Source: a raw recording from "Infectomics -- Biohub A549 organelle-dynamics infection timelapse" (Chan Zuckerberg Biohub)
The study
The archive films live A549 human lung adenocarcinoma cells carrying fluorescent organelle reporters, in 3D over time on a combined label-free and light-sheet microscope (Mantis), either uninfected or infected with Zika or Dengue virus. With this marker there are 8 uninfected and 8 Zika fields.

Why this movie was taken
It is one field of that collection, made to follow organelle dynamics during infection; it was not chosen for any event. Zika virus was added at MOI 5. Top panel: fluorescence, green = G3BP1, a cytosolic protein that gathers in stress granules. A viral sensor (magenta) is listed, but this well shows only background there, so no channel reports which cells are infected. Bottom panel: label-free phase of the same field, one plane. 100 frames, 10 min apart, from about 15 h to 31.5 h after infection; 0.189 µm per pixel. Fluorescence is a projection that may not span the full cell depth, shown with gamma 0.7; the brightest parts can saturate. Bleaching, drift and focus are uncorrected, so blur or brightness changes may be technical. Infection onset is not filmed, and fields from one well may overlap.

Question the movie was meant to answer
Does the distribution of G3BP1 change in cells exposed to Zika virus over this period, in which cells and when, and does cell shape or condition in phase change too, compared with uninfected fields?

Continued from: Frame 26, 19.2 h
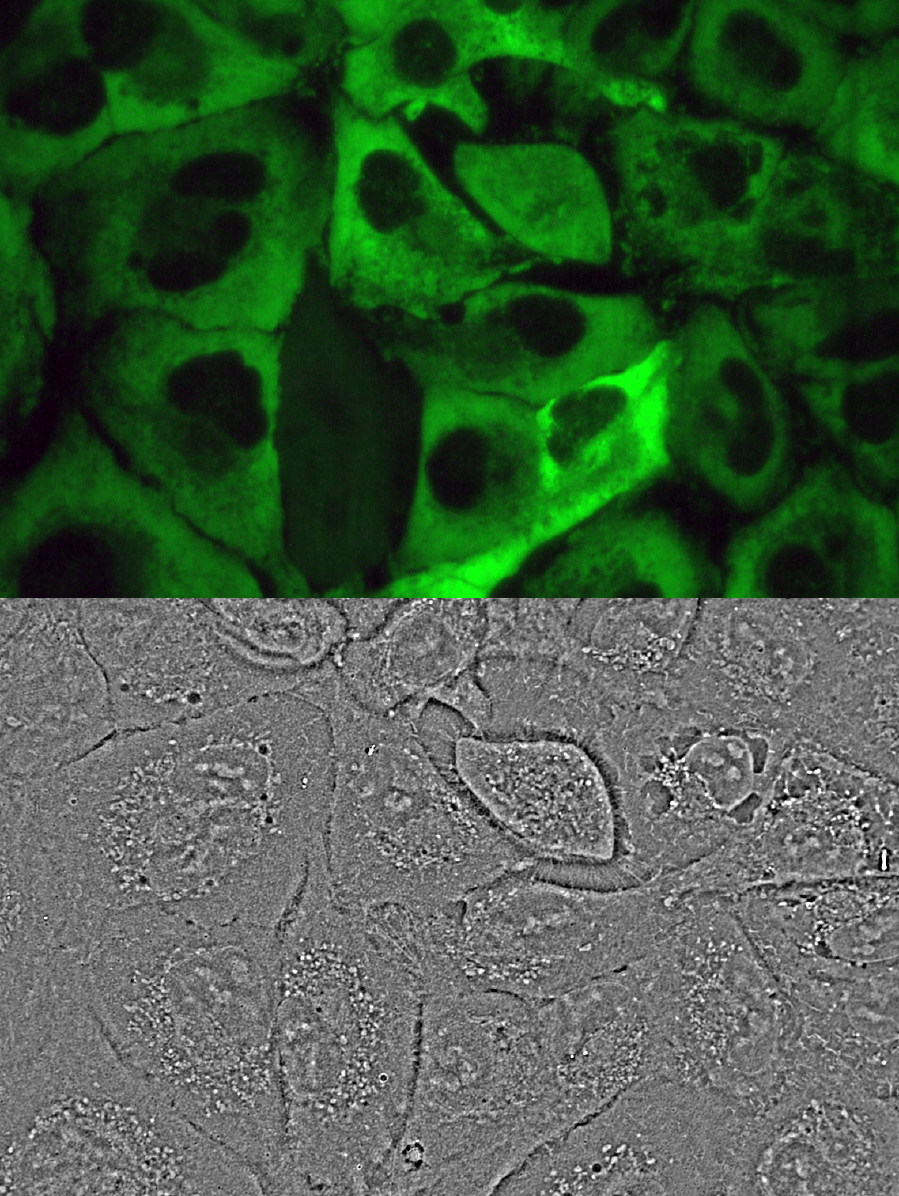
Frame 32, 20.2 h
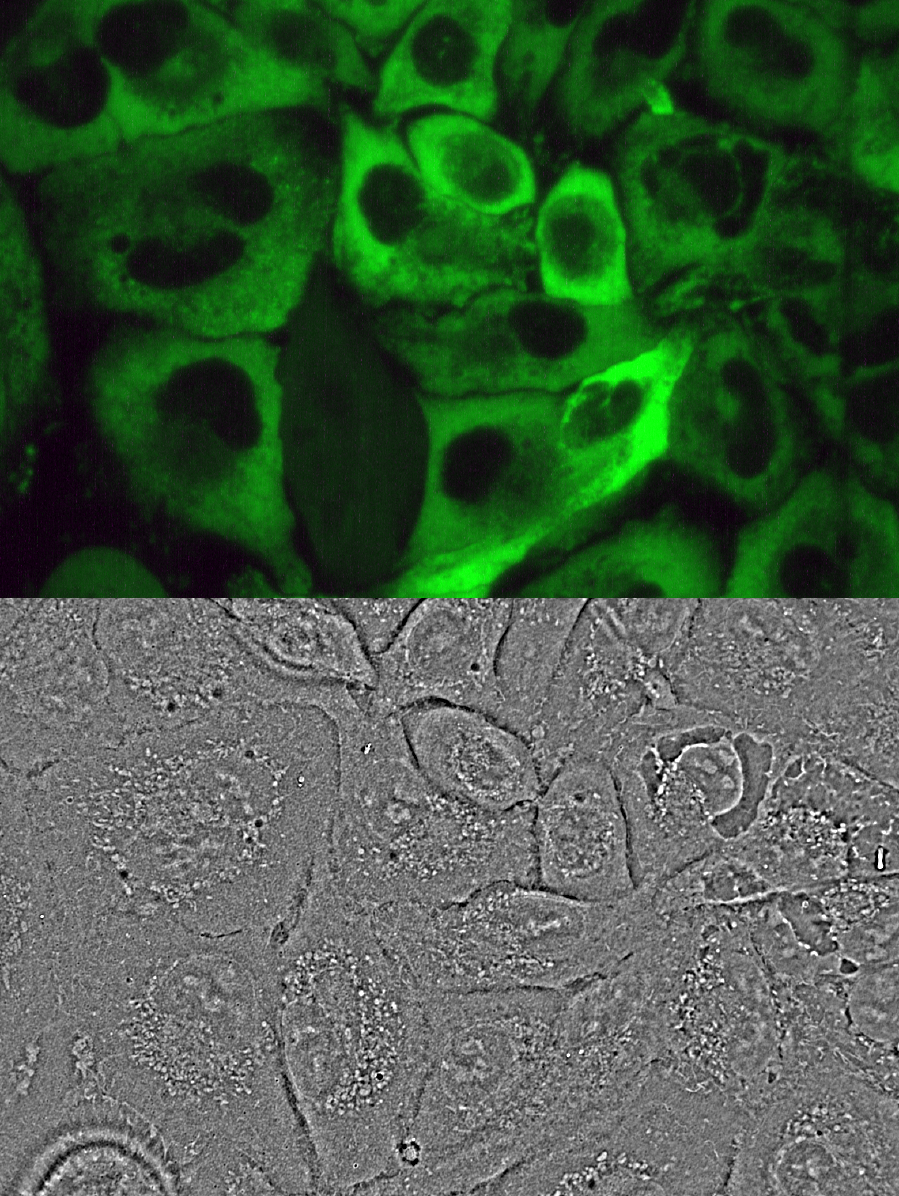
The bright upper cell completes division, confirming mitosis. It rounds at 19.3 h, then cleaves into two lobes with a ruffled, blebbing surface by 19.5 h, as expected when cortical actomyosin contracts. Its daughters separate and spread from 19.7 h, while small, dim nuclei appear and enlarge. G3BP1 exclusion remains incomplete, fitting envelopes reforming around chromatin and nuclei expanding by import. A lower-left cell also rounds up within retraction fibres and fills evenly with G3BP1, probably another mitotic entry. Exposure has therefore not stopped proliferation here, though these cells may be uninfected.

The vacuolating cell's separate compartments enlarge into broad crescents around its nucleus, probably by fusion and fluid influx. Similar swelling now affects neighbours at the right edge, yet they stay attached and form no clear granules.

The strongly expressing lower cell develops a deep nuclear cleft again, with G3BP1-rich cytoplasm projecting into it; this argues against passive rounding or repair. Faint puncta in the large left cell at 20.2 h are too recent to call stress granules.

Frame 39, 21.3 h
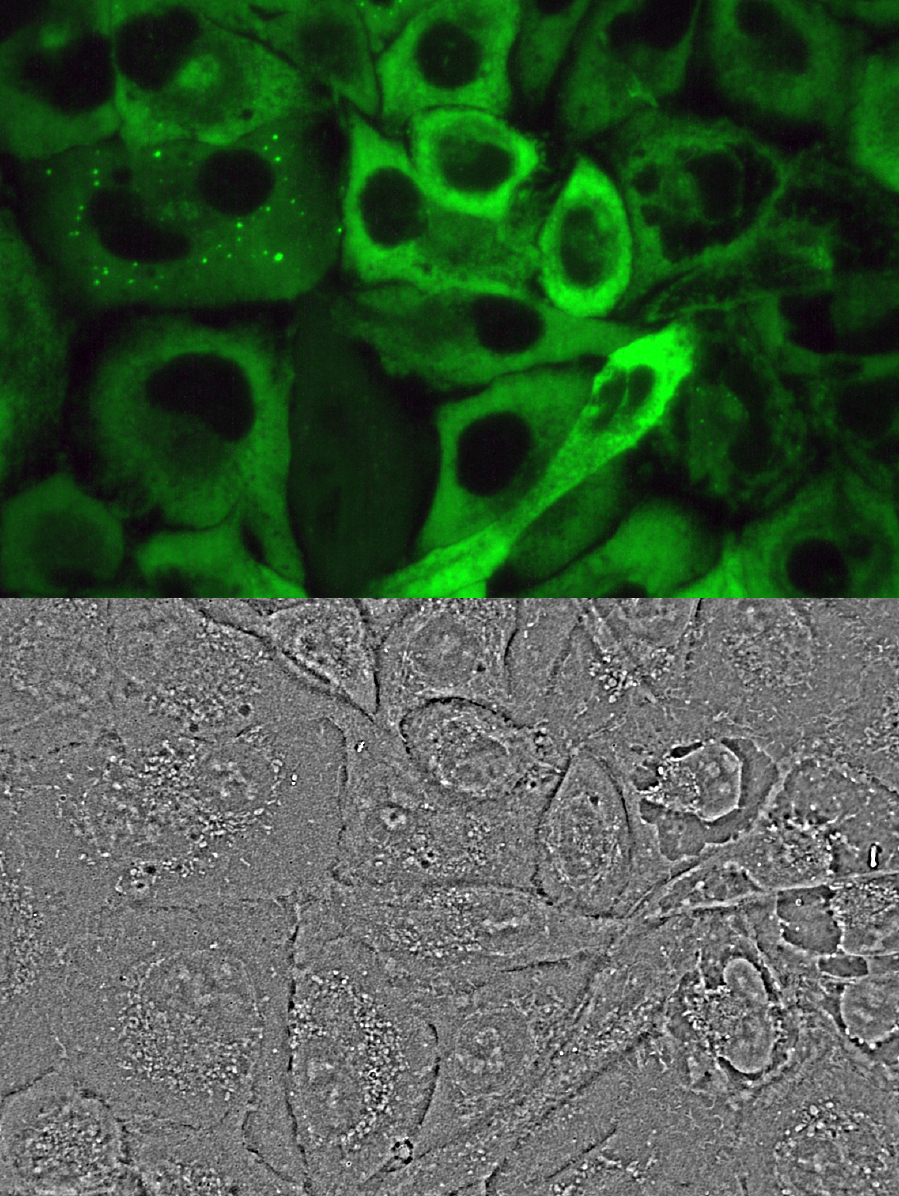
The large left cell, which has two G3BP1-free nuclei, has condensed its G3BP1 into what are probably stress granules, so the faint puncta at 20.2 h were the start of a real response. Fine speckles persist to 20.8 h, then sharpen by 21.0 h into scattered bright bodies. By 21.3 h roughly half as many remain, some larger, in smoother, dimmer cytoplasm. This fits nucleation, then coarsening by fusion or growth, with G3BP1 drawn from the diffuse pool. This cell is only a modest expresser, so high reporter level cannot be the general trigger. It stays spread and unvacuolated; infection remains unproven.

Vacuolation instead advances among the right-hand cells. The cell beside the strongly expressing one swells compartments from about 20.7 h, and they nearly encircle its nucleus by 21.3 h, when only a few fine puncta are visible in it. The two responses therefore need not develop together.

The rounded lower-left cell blebs vigorously at 20.5–20.7 h, then two spreading cells appear there, supporting completed mitosis. The earlier daughters' nuclei exclude G3BP1 better, consistent with nuclear rebuilding. The strongly expressing cell narrows into a spindle, its nucleus still cleft.

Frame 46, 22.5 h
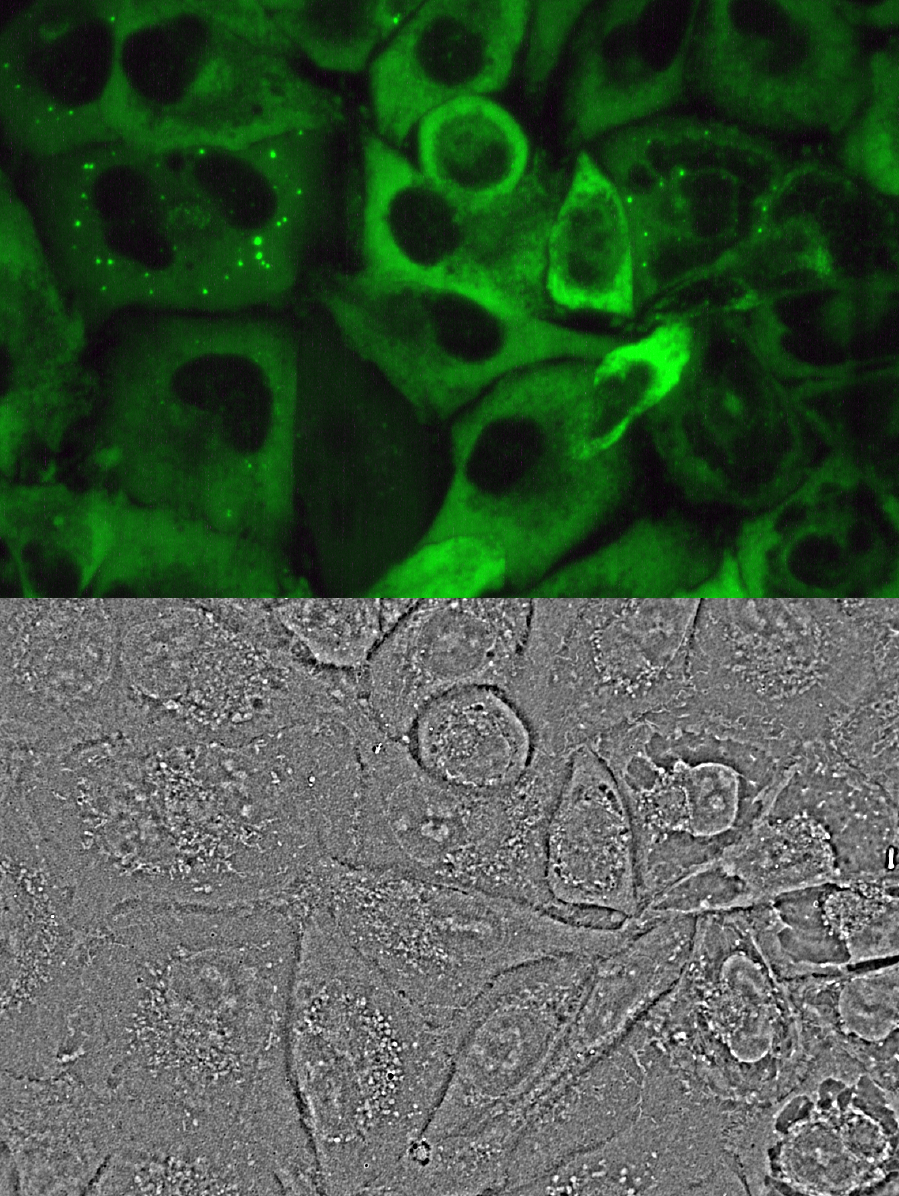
Stress granule assembly is spreading to more cells. The upper vacuolating cell carries distinct G3BP1 puncta around its nucleus from 21.8 h to 22.5 h, so vacuolation and probable stress granules can occur together. The swollen compartments and the translation block could share a cause, such as ER stress acting through PERK, or viral RNA acting through PKR, but neither is tested here. The binucleate cell keeps its granules for over an hour, some larger and clustered, consistent with sustained stress. The large cell below it forms many fine puncta by 21.8 h that mostly fade by 22.2 h, a brief response, while faint ones emerge in the upper-left cell. A focus change could exaggerate these smaller responses.

A lower-right cell develops large perinuclear vacuoles by 22.0 h. The upper bright cell rounds up but still largely excludes G3BP1 from its nucleus, suggesting weakened adhesion rather than open mitosis. The strongly expressing cell and the bright lobe below it are probably one cell: the lobe shows no nucleus, and phase shows a continuous strip of cytoplasm between them after the G3BP1-bright bridge fades at 22.0 h. The bridge has therefore probably thinned over or under a neighbouring cell, while the nucleus and most of the protein in the upper part stay at the far end.

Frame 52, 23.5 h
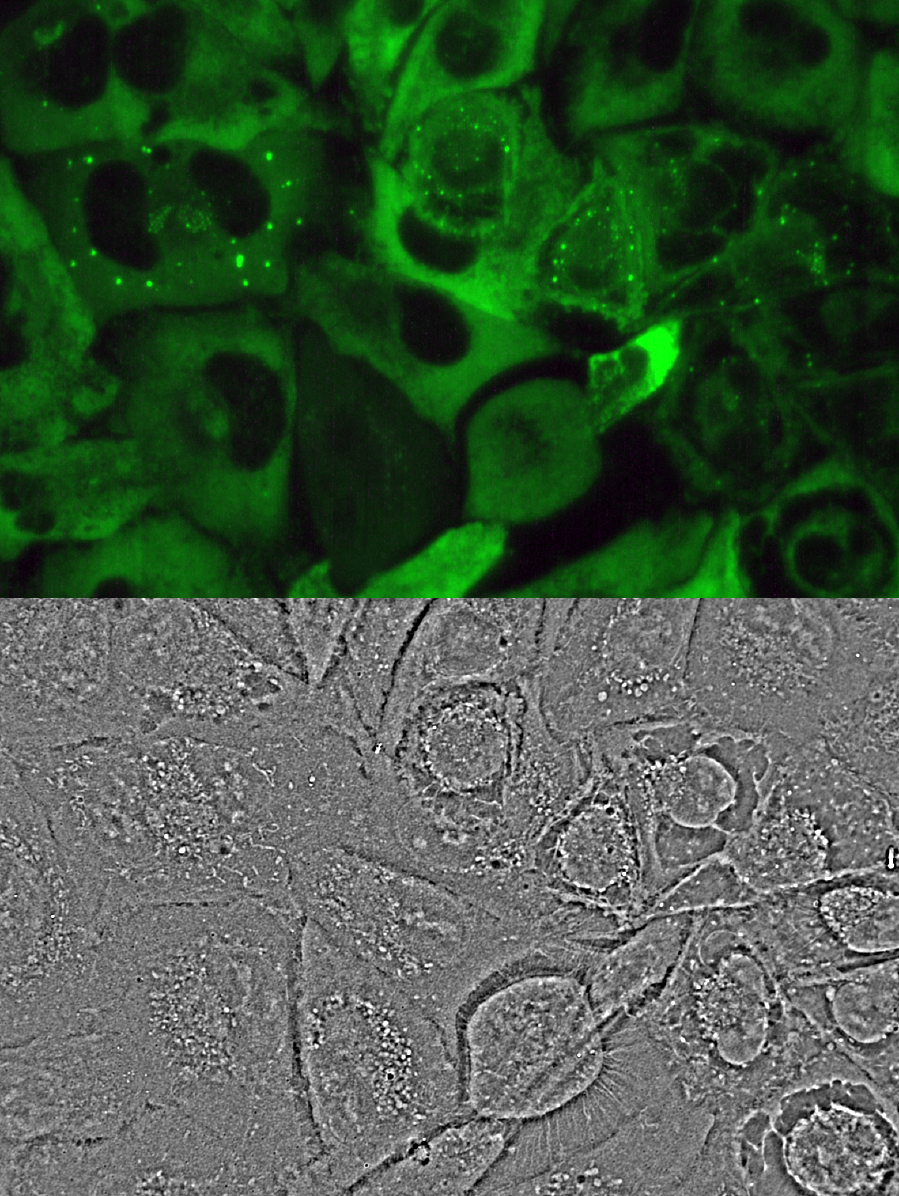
Two sister cells now condense G3BP1 almost together, probably into stress granules as translation stalls. The round cell and its pointed neighbour are the two daughters of the bright upper cell that divided at 19.5 h, and they can be followed continuously from that cleavage. Both first become mottled by small G3BP1-free compartments at 22.7–23.0 h. Puncta then appear abruptly, by 23.2 h in the round cell and 23.3 h in the pointed one. Such timing in sisters suggests they inherited a shared state, perhaps the same viral load, reporter level or stress history, although chance and their shared surroundings are not excluded. Their diffuse signal drops more than the small puncta seem able to explain, so flattening, vacuole displacement or leakage may contribute. The round cell broadens without dividing, supporting interphase rounding.

Further right, the probable granules persist or spread. Swollen compartments join into a broader moat around the lower-right cell's nucleus. The binucleate cell keeps fewer, larger granules beyond two hours, consistent with coarsening.

The large lower-central cell instead rounds within ten minutes onto retraction fibres while G3BP1 fills its nuclear area, probably mitotic entry.

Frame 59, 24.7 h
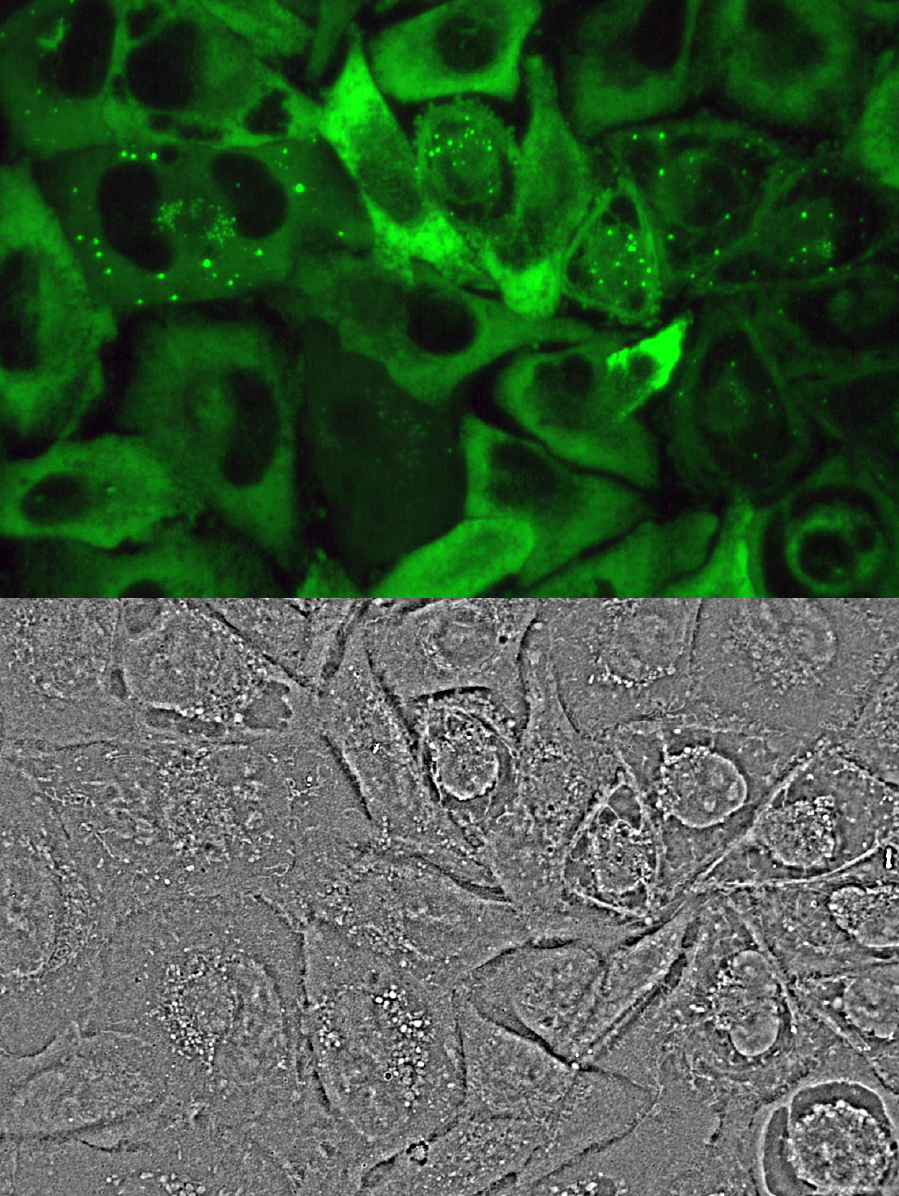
The lower-central cell completes division, confirming the suspected mitosis. It tightens into a sphere at 23.7-23.8 h with a narrow G3BP1-poor bar inside, probably aligned chromosomes excluding the protein. By 24.0 h it has become two blebbing lobes, and by 24.3 h two daughters are spreading with G3BP1-excluding nuclei. Neither daughter shows granules, so division and visible stress remain confined to different cells here.

Stress deepens in the two upper granule-bearing cells. Their puncta become fewer and larger, consistent with coarsening, while rounded G3BP1-free vacuoles enlarge in the pointed cell. Adjacent bright cells stay granule-free, again arguing against expression level alone.

Vacuolation is not one-way: the first vacuolating cell loses most of its perinuclear crescents by 24.7 h but keeps puncta, perhaps because compartments drained or fused outward. The lower-right cell's moat instead widens. The binucleate cell sustains its granules; the finer specks between its nuclei overlie crowded vesicles and may be organelle-associated signal rather than granules.

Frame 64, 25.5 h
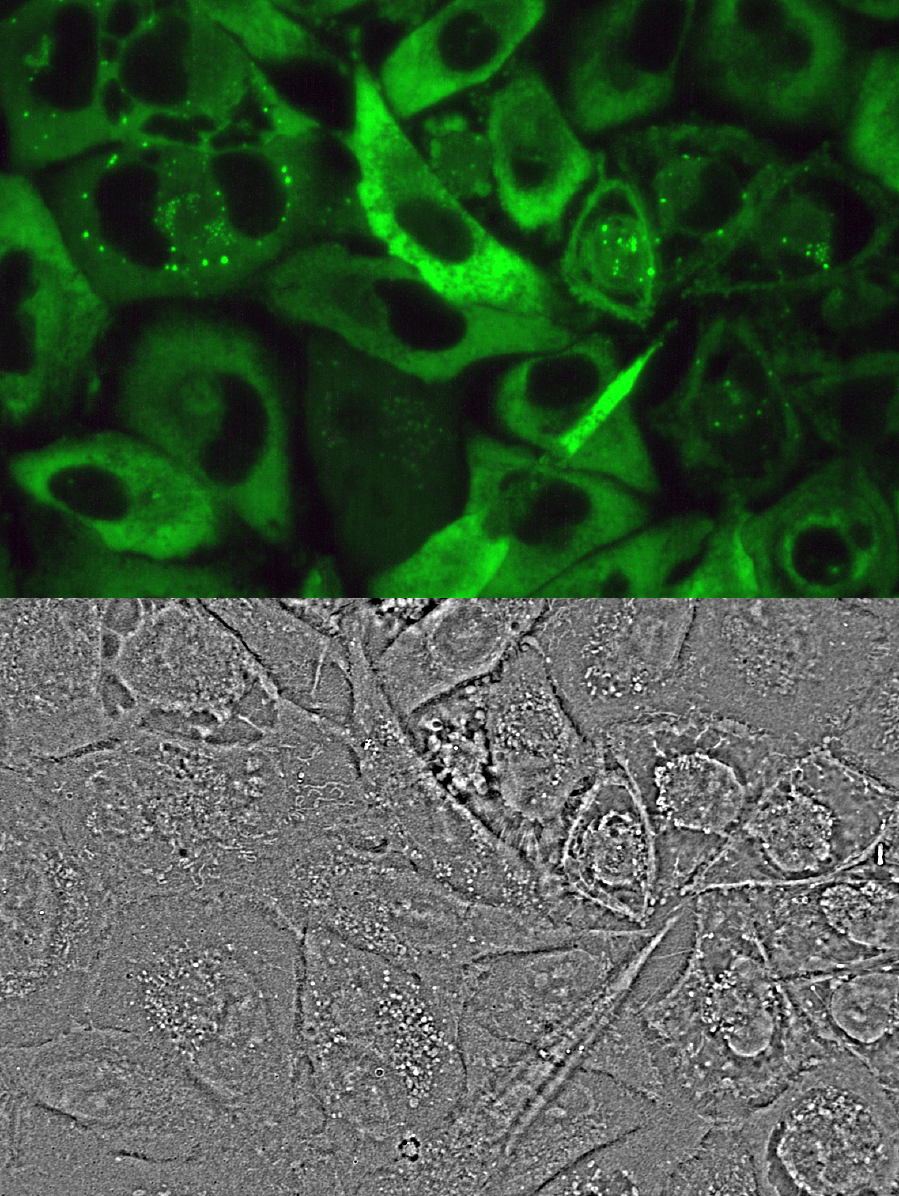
The round granule-bearing upper cell is probably dying, the first likely death in this field. It keeps its G3BP1 granules while narrowing into a lens through 25.2 h. By 25.3 h it collapses, and by 25.5 h phase shows a cluster of blebs, while G3BP1 is left in dim lobes. Such blebbing fits apoptotic actomyosin contraction, but lytic death is possible, since G3BP1 was already fading. In other work, Zika-infected cells also die by a paraptosis-like route after ER-derived vacuolation (PMC6971992), and this cell had vacuolated. Mitosis is unlikely without smooth rounding first. Its bright neighbours stay granule-free, one drawing in its lower end.

The pointed sister survives with clustered granules, but its separate vacuoles give way to a nearly continuous perinuclear moat, suggesting fusion. The lower-right cell does the reverse: its wide moat narrows and is largely gone by 25.5 h, and G3BP1-containing cytoplasm again surrounds the nucleus. Loss this fast favours drainage or discharge, so swelling does not by itself commit a cell to death.

The strongly expressing cell is shifting its body along its own length. Its upper part thins into a spindle, the nucleus no longer lies in the bright end at 25.3 h, and a dim, mottled strip of the cell extends toward its lower lobe. The binucleate cell's granules persist.

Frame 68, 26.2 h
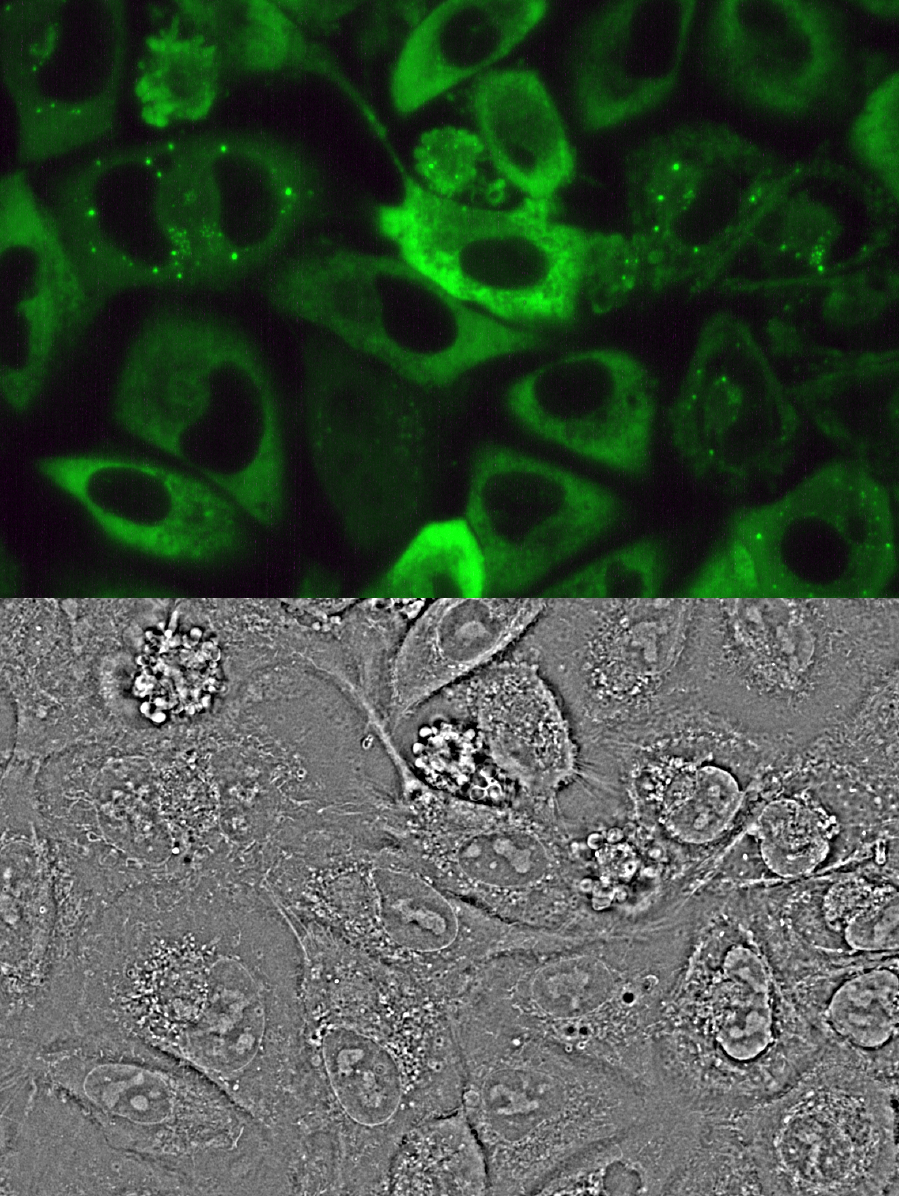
Death is spreading among the stressed cells. An upper-left cell, whose swollen vacuoles already crowded its nucleus at 25.5 h without bright granules, shrinks by 25.7 h and blebs by 25.8 h. The pointed cell keeps its granules and drawn-out outline through 25.8 h, then collapses into blebs by 26.0 h, only about 40 minutes after its round sister, so the pair that vacuolated and formed granules together also die close together. All three had vacuolated, but the upper-left cell had no clear granules, so vacuolation tracks these deaths better, perhaps through shared ER or viral stress. Rapid contraction and blebbing favour apoptosis, though the preceding vacuolation also fits paraptosis-like death, and lysis remains possible. The round cell's remains still hold a few G3BP1 puncta.

The strongly expressing cell finishes moving into its lower lobe. Its nucleus, previously in the upper part, lies inside the lobe by 25.7–25.8 h, and the emptied upper spindle thins to a thread and is gone by 25.8 h. The cell has therefore carried its nucleus and cytoplasm forward past the newly divided daughters and drawn in its tail, as a migrating cell does. The neighbouring upper bright cell draws its upper arm into a thin strand and broadens beside the dead cells, still granule-free.

The binucleate cell's granules persist. The lower-right cell, having lost its moat, shows small puncta from 25.8 h, possibly new granules.

